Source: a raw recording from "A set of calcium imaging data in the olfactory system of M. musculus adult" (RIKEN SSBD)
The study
In vivo two-photon GCaMP imaging of the adult mouse olfactory system (sensory neuron cell bodies, their axon terminals in glomeruli, and mitral/tufted cells), comparing activity during nasal airflow and during odors at several dilutions.

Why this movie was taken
It is one trial of a series; this one tests an increase in nasal airflow (rates unknown), and another gives benzaldehyde. The site is olfactory bulb glomeruli, with signal inferred to come from mitral/tufted cell dendrites; GCaMP variant not recorded. Artificial sniffing runs at one cycle per 0.6 s (inferred). Stimulus times are not recorded; onset near 43 s is inferred from signal timing in sampled trials of the series, and the end is unknown. Both panels show the same 509 x 24 µm strip, 0.66 µm per displayed pixel. Top: fluorescence (gray). Bottom: dF/F against the mean of 36-41 s, 4 µm blur: black no change, red +30%, yellow +80%, white +150% or more, blue -25%, cyan -50%. 264 frames, 0.106 s apart, each the mean of 3 scans, cover 36.0-63.9 s of a 70 s recording. No motion or bleaching correction, so movement or drift can mimic signal; detector offset not subtracted. The trial was not chosen for its content and may be uneventful.

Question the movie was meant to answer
Does calcium signal in this strip change when nasal airflow is increased, and if so where, when and in which direction?

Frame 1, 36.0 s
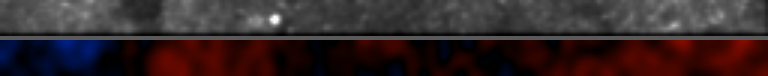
The strip crosses the glomerular layer of the olfactory bulb. In the mouse, sensory neurons expressing the same odorant receptor send their axons to shared glomeruli, with a median effective diameter near 78 µm (PMC12686850), so 509 µm could span several. There they release glutamate onto the apical dendritic tufts of mitral and tufted cells, while local periglomerular and short-axon cells shape that drive, largely by inhibition. GCaMP here probably reports calcium entering those tufts during synaptic input and spiking. Work elsewhere shows that airflow alone drives sensory axons in about half of all glomeruli, probably through mechanosensitive sensory neurons (reviewed in PMC13116878), so stronger flow could excite some glomeruli and, through lateral inhibition, suppress others.

For now the dendrites are in their pre-stimulus state, with artificial sniffing presumably already drawing air. Resting fluorescence is granular, as expected of packed fine neuropil; a darker gap may be a vessel or a border between glomeruli, and a compact bright spot about 8 µm across may be a small cell body. Signal sits about 4% below baseline on one side of the gap and nearly 10% above it on the other and toward the far end. This patchiness probably reflects ongoing or sniff-locked activity, though small movements could contribute; one frame cannot separate them.

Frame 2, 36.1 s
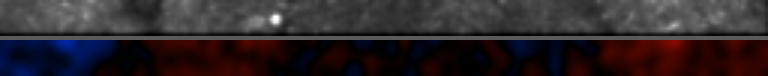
The mitral/tufted dendrites remain in their pre-stimulus state, and no response has begun. The broad pattern holds: tissue on one side of the dark gap is still below its 36-41 s mean, and the far end is still above it. Photon noise is independent from one frame to the next, so patches this wide that persist are unlikely to be noise alone. They could be slow differences in calcium between glomeruli, one phase of the 0.6 s sniff cycle, of which this interval covers about a sixth, or a small offset in tissue position.

The neuropil just beyond the gap loses about half of its excess signal, from roughly 9 to 5% averaged over a stretch about 60 µm wide. A drop over so wide a patch is too large for noise and is not confined to the gap's edge, so falling calcium is a reasonable reading, though a slight focus change is not excluded. The fine mottling in the middle of the strip rearranges completely, as noise would. Whether any patch follows the sniff needs a full cycle to judge.

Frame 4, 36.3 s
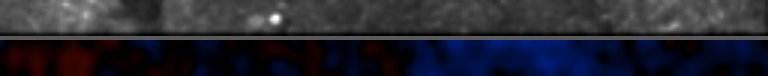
The dendritic tufts are probably fluctuating within a sniff cycle rather than holding fixed calcium levels. Over 0.2 s, about a third of a cycle, the pattern largely reverses. Tissue on the near side of the gap climbs from below its mean to modestly above it, the far end loses its excess, and a broad stretch just before the far end falls below baseline, deepening over successive frames. The earlier idea of slow differences between glomeruli now looks unlikely, and the fading signal just beyond the gap continues down to near baseline.

Opposite changes on the two sides could mean that glomeruli peak at different sniff phases, as known from other work, with inhibition perhaps helping the decline. The compact bright spot stays in place, arguing against large sideways movement, but breathing- or pulse-linked focus shifts could also do this. Recurrence every 0.6 s would favour sniff locking, though sniff-linked movement could recur too. This precedes the inferred airflow onset, so it is background, not the response.

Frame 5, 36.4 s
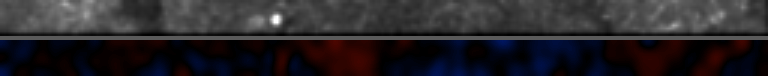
The mitral/tufted dendrites are still fluctuating around baseline before the inferred airflow onset, with no sustained response. The near side of the gap loses most of its modest rise within 0.1 s, and the depressed stretch before the far end recovers most of the way to its mean. A patch about 40 µm wide just beyond the bright spot rises slightly, as do parts of the far end.

A wide dip that deepened and is now refilling could be one sniff-linked trough, with calcium re-entering the tufts as sensory input returns. The near-side fall, about 4% of resting fluorescence in 0.1 s, is no faster than the far end's own fall a moment earlier and larger than noise over so wide an area. Near-side tufts may therefore follow the sniff at a later phase, although a small focus shift could do the same. The new patch approaches glomerular size but has appeared only once. Less than one cycle has passed, so sniff locking remains untested.

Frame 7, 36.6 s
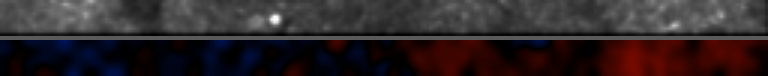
Mitral/tufted dendrites across the far half of the strip are probably taking up calcium together in a sniff-linked rise. The stretch that had dipped climbs above its mean within about 0.1 s and stays up in the next frame, a fast-rise, sustained course that fits GCaMP better than noise. The increase, about 8% on average and up to about 15%, is strongest in the brighter neuropil at the far end and begins near that tissue's border, as a glomerulus-sized unit of shared input might. A second raised zone about 60 µm wide lies nearer the middle, with weaker signal between them.

Tissue on the near side of the gap is again slightly below baseline. About one 0.6 s cycle after the start, this partly restores the opening pattern, but the excess just beyond the gap has not returned. One partial recurrence modestly favours sniff locking without excluding sniff-linked focus shifts. The patch beyond the bright spot has faded, weakening my suggestion that it was a glomerulus.

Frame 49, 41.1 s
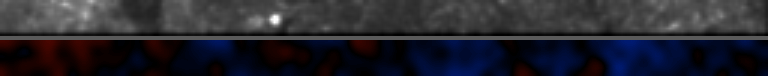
The mitral/tufted dendrites keep a steady resting sniff rhythm, with no sustained change. Across the far half, calcium rises and falls about every 0.6 s, by roughly 12% of baseline from trough to peak, cycle after cycle and nearly in step between zones. Such regularity makes sniff locking the best reading, although sniff-linked focus shifts would share the period. At 41.1 s the far zones are near a trough and the near side of the gap is slightly above its mean, the reverse of 36.6 s; the two times lie about 7.5 sniffs apart, so opposite phases explain this.

In the latest cycle, a zone about 65 µm wide just before the far end rises to about 15% above baseline, and to nearly 30% at its brightest point, within about 0.2 s, then falls back over the next 0.3 s. It had also peaked above 10% in the sniff before. Its width and fairly sharp borders suggest one glomerulus whose tufts share a burst of sensory input. Tissue just beyond the gap had a similar small excess of its own near 39.0 s.

The far half therefore pulses together, as it seemed to at 36.6 s, while separate glomeruli probably vary in strength from sniff to sniff.

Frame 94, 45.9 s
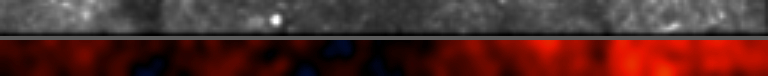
The mitral/tufted dendrites respond abruptly to what is probably the stronger airflow. Up to 43.5 s the far half keeps its resting rhythm, a few percent below its mean. Then, within one sniff, calcium there climbs in about 0.3 s to some 60% above baseline by 43.9 s, with a second, similar or slightly higher peak at 44.5 s. All responding zones start within about 0.1 s of one another, as expected if one sniff of faster air drives their sensory neurons together.

The response is patchy, as glomeruli with different inputs would produce. Two far zones, about 60 and 100 µm wide, are strongest, split by a narrow weaker seam. The zone nearer the middle and tissue from the gap almost to the bright spot reach about 30%, while the stretch beyond the spot stays under 10%. The near side of the gap shows only its usual small swings, so there is no inhibition to claim there. A uniform focus shift fits this poorly; a local one remains possible.

Pulses every 0.6 s, about 25 points from trough to peak and twice their resting size, ride on the rise. Their troughs fall from about 35% to about 20% by 45.9 s, so the sustained part is already declining, through sensory adaptation or recruited inhibition. Mechanosensitive sensory input could drive the response, but odor traces in faster air could too.

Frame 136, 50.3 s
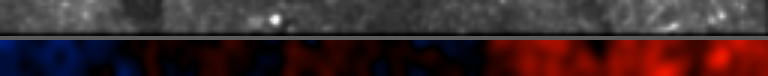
The far-half mitral/tufted dendrites lose most of their sustained calcium while keeping strong sniff pulses. Averaged over each sniff, the two far zones fall from about 25-30% to about 10-15% above baseline. Pulse troughs sink from about 20% to 5% or less, yet the pulses themselves stay near 17-20 points, still well above their resting size. By the end the far zones peak at 20-25%, and locally about 35%, near 49.8 s, fall almost to baseline by 50.1 s and climb again at 50.3 s.

Signal that nearly resets each cycle shows that the indicator can follow single sniffs, so the earlier high troughs probably reflected continuing drive between pulses as well as slow GCaMP decay. That steady part adapts, through tiring sensory neurons or growing inhibition, more than the inhalation-locked part does.

The same two far zones lead, still split by the weak seam, as separate glomeruli might be. The middle zone has lost its sustained rise and pulses around baseline. Near-side tissue averages about 2% below its mean and swings by a few percent at roughly the sniff phase and size it had at rest. Because those swings did not grow with the far zones' pulses, lateral inhibition from them is an unlikely cause; a later sniff phase or sniff-linked tilt fits better.

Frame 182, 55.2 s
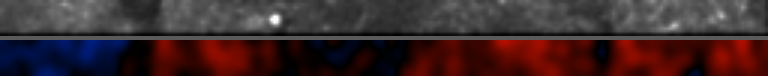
The mitral/tufted dendrites in the far half remain active at a reduced, steady level, so the stronger airflow probably continues. Through most of this stretch the two far zones average about 12% above baseline and pulse every 0.6 s by about 17-19 points, one and a half times their resting size, peaking near 20-25% with troughs just above baseline. After its rapid decline, the response has settled onto a plateau: whatever adapted the sustained drive has largely run its course. Only in the last sniffs does it weaken, with peaks of about 15-19% near 54.6 s and about 12% at 55.2 s.

The two far zones keep their separating seam. Tissue about 65 µm wide just beyond the gap pulses with them by about 8 points, nearly in phase, perhaps a glomerulus sharing their sniff timing.

Near-side tissue swings both ways: it rises about 6% above its mean as the far zones fall, then dips by about 6% at 55.2 s. Its average stays roughly 3% below the mean, a deficit too small to establish suppression. The swings lag the far zones by roughly 0.2 s, as at rest, so a delayed sniff phase or sniff-linked tilt fits better than inhibition recruited by airflow. A small dip at the bright spot's edge suggests slight drift, too local to explain the pulses.

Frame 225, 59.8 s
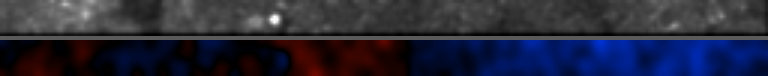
The far-half mitral/tufted dendrites stop responding and fall below their resting level, probably because airflow has dropped back. The zone just before the far end loses its raised pulses after 55.2 s, and the far end gives its last clear one, about 10%, near 55.8 s. Both then sink, reaching troughs near -15% at 57.3-57.9 s and averaging about 10% below baseline afterwards. Sniff pulses continue at only about 7 points, smaller than before the response. Adapted sensory neurons, or lingering inhibition, could leave these tufts with less drive than at rest.

Other tissue behaves differently. The middle zone dips only briefly and less, and tissue just beyond the gap stays near baseline with a pulse of about 13% at 58.8 s. Tissue about 80 µm wide just beyond the bright spot, which pulsed weakly around baseline, rises to nearly 10% at 57.5-58.6 s before easing, and the near side moves from about 5% below its mean to slightly above it. Uniform bleaching would not spare these regions, or set in within two seconds.

The deficit matches the two zones that had been raised and fades toward the middle, which suggests suppression or reduced drive in the responding glomeruli. It includes the seam, however, and opposite changes across the strip could come from tissue tilt, so a focus change remains an alternative.

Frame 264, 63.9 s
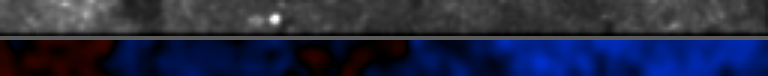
The far-half mitral/tufted dendrites remain below their resting mean but still pulse with the sniff cycle. The two far zones average 8-10% below baseline, easing only slightly through this stretch, and pulse every 0.6 s by about 8 points. They are down about 10-13% at 63.3 s, recover to about -4% at 63.6 s and sink again to about -13% by 63.9 s. Sniff-locked input therefore probably continues on a lowered calcium level, through adaptation or inhibition that outlasts the response by at least eight seconds.

Near-side tissue is above its mean as the far zones sink and slightly below it as they recover, so a phase difference or sniff-linked tilt still fits. The middle zone and the tissue beyond the bright spot have returned close to baseline, so the deficit is now largely confined to the far zones. Tissue between the gap and the bright spot slips to about 5% below baseline in the last sniff, having been slightly above it a sniff earlier, which is too brief to indicate drift or bleaching.

The best-supported airflow response is the far-half step at 43.6 s, which peaked by 44.5 s, thinned to a pulsing plateau and ended near 55.8 s. The deficit since then is clear; suppression as its cause remains uncertain.

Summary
Sensory neurons drive mitral/tufted tufts within glomeruli, and local inhibition shapes that drive; GCaMP reports the resulting dendritic calcium. From 36 to 43.5 s the far half pulsed with a regular 0.60 s sniff rhythm of about 12% of baseline. At 43.6 s calcium stepped up in all responding zones within about 0.1 s, reaching some 60% in the two far zones by 43.9 s and 62-66% at 44.5 s. The sustained part then fell over about 6 s, leaving a plateau averaging about 12% from 50 to 55 s. Pulses were about 25 points at first and then held near 17-20, so the plateau was an active response, not a return to rest. The last raised pulse came near 55.8 s. Calcium then fell below baseline, lowest near 57.9 s, and stayed about 8-10% low with small pulses to 63.9 s. This timing suggests that stronger airflow ended near 55-56 s.

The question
Yes for the signal, with the cause less certain. It rises in the far half from 43.6 to about 55.8 s, strongest in two zones split by a seam. The middle zone and tissue just beyond the gap rise by up to 30% for about two seconds, then fade, while the stretch beyond the bright spot rises under 10%. The near side shows no sustained rise. After the response the two far zones fall below baseline, while tissue beyond the bright spot and the near side end slightly above it. In the benzaldehyde trial, apparently of the same field, the strongest early responses are instead in the middle zone and just beyond the gap, and the far end first dips. The zones therefore respond independently, which favours neural activity over a stereotyped tissue shift. Sideways drift averaged under 0.4 µm. But airflow times are unrecorded, one airflow trial was seen, and local focus shifts or odor traces remain possible.

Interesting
1. The sustained part of the response adapts strongly, while the sniff pulses shrink only modestly and stay above resting size. Sensory adaptation or recruited inhibition could cause this. I am fairly sure of the change, unsure of the cause. In odor work, prolonged stimulation habituates glomeruli mainly at the sensory neurons (PMC4585128). Imaging sensory terminals under the same airflow, or blocking bulbar inhibition, would separate them.

2. Calcium undershoots when the response ends, mainly in the zones that responded most. In the benzaldehyde trial the undershoot is instead mainly in the middle zone, that odor's strongest early responder, and is absent from the far zones. This argues against bleaching or a fixed focus drift. It could be post-stimulus inhibition or reduced drive from adapted sensory neurons; in other work, calcium suppression in these cells nearly always came with reduced glutamate input (PMC8059884). Confidence is fairly good for a neural origin, low for which one; varying airflow duration while imaging glutamate would test it.

3. Near-side tissue swings by about 4% in the sniff rhythm, roughly 0.2 s after the far zones, before, during and after the response. Its size did not follow the far zones' pulses, so lateral inhibition from them is unlikely; a different sniff phase or sniff-linked tilt remains. Confidence in a neural origin is low; sniff-triggered averages with a calcium-insensitive reference dye, then naris occlusion, would help.

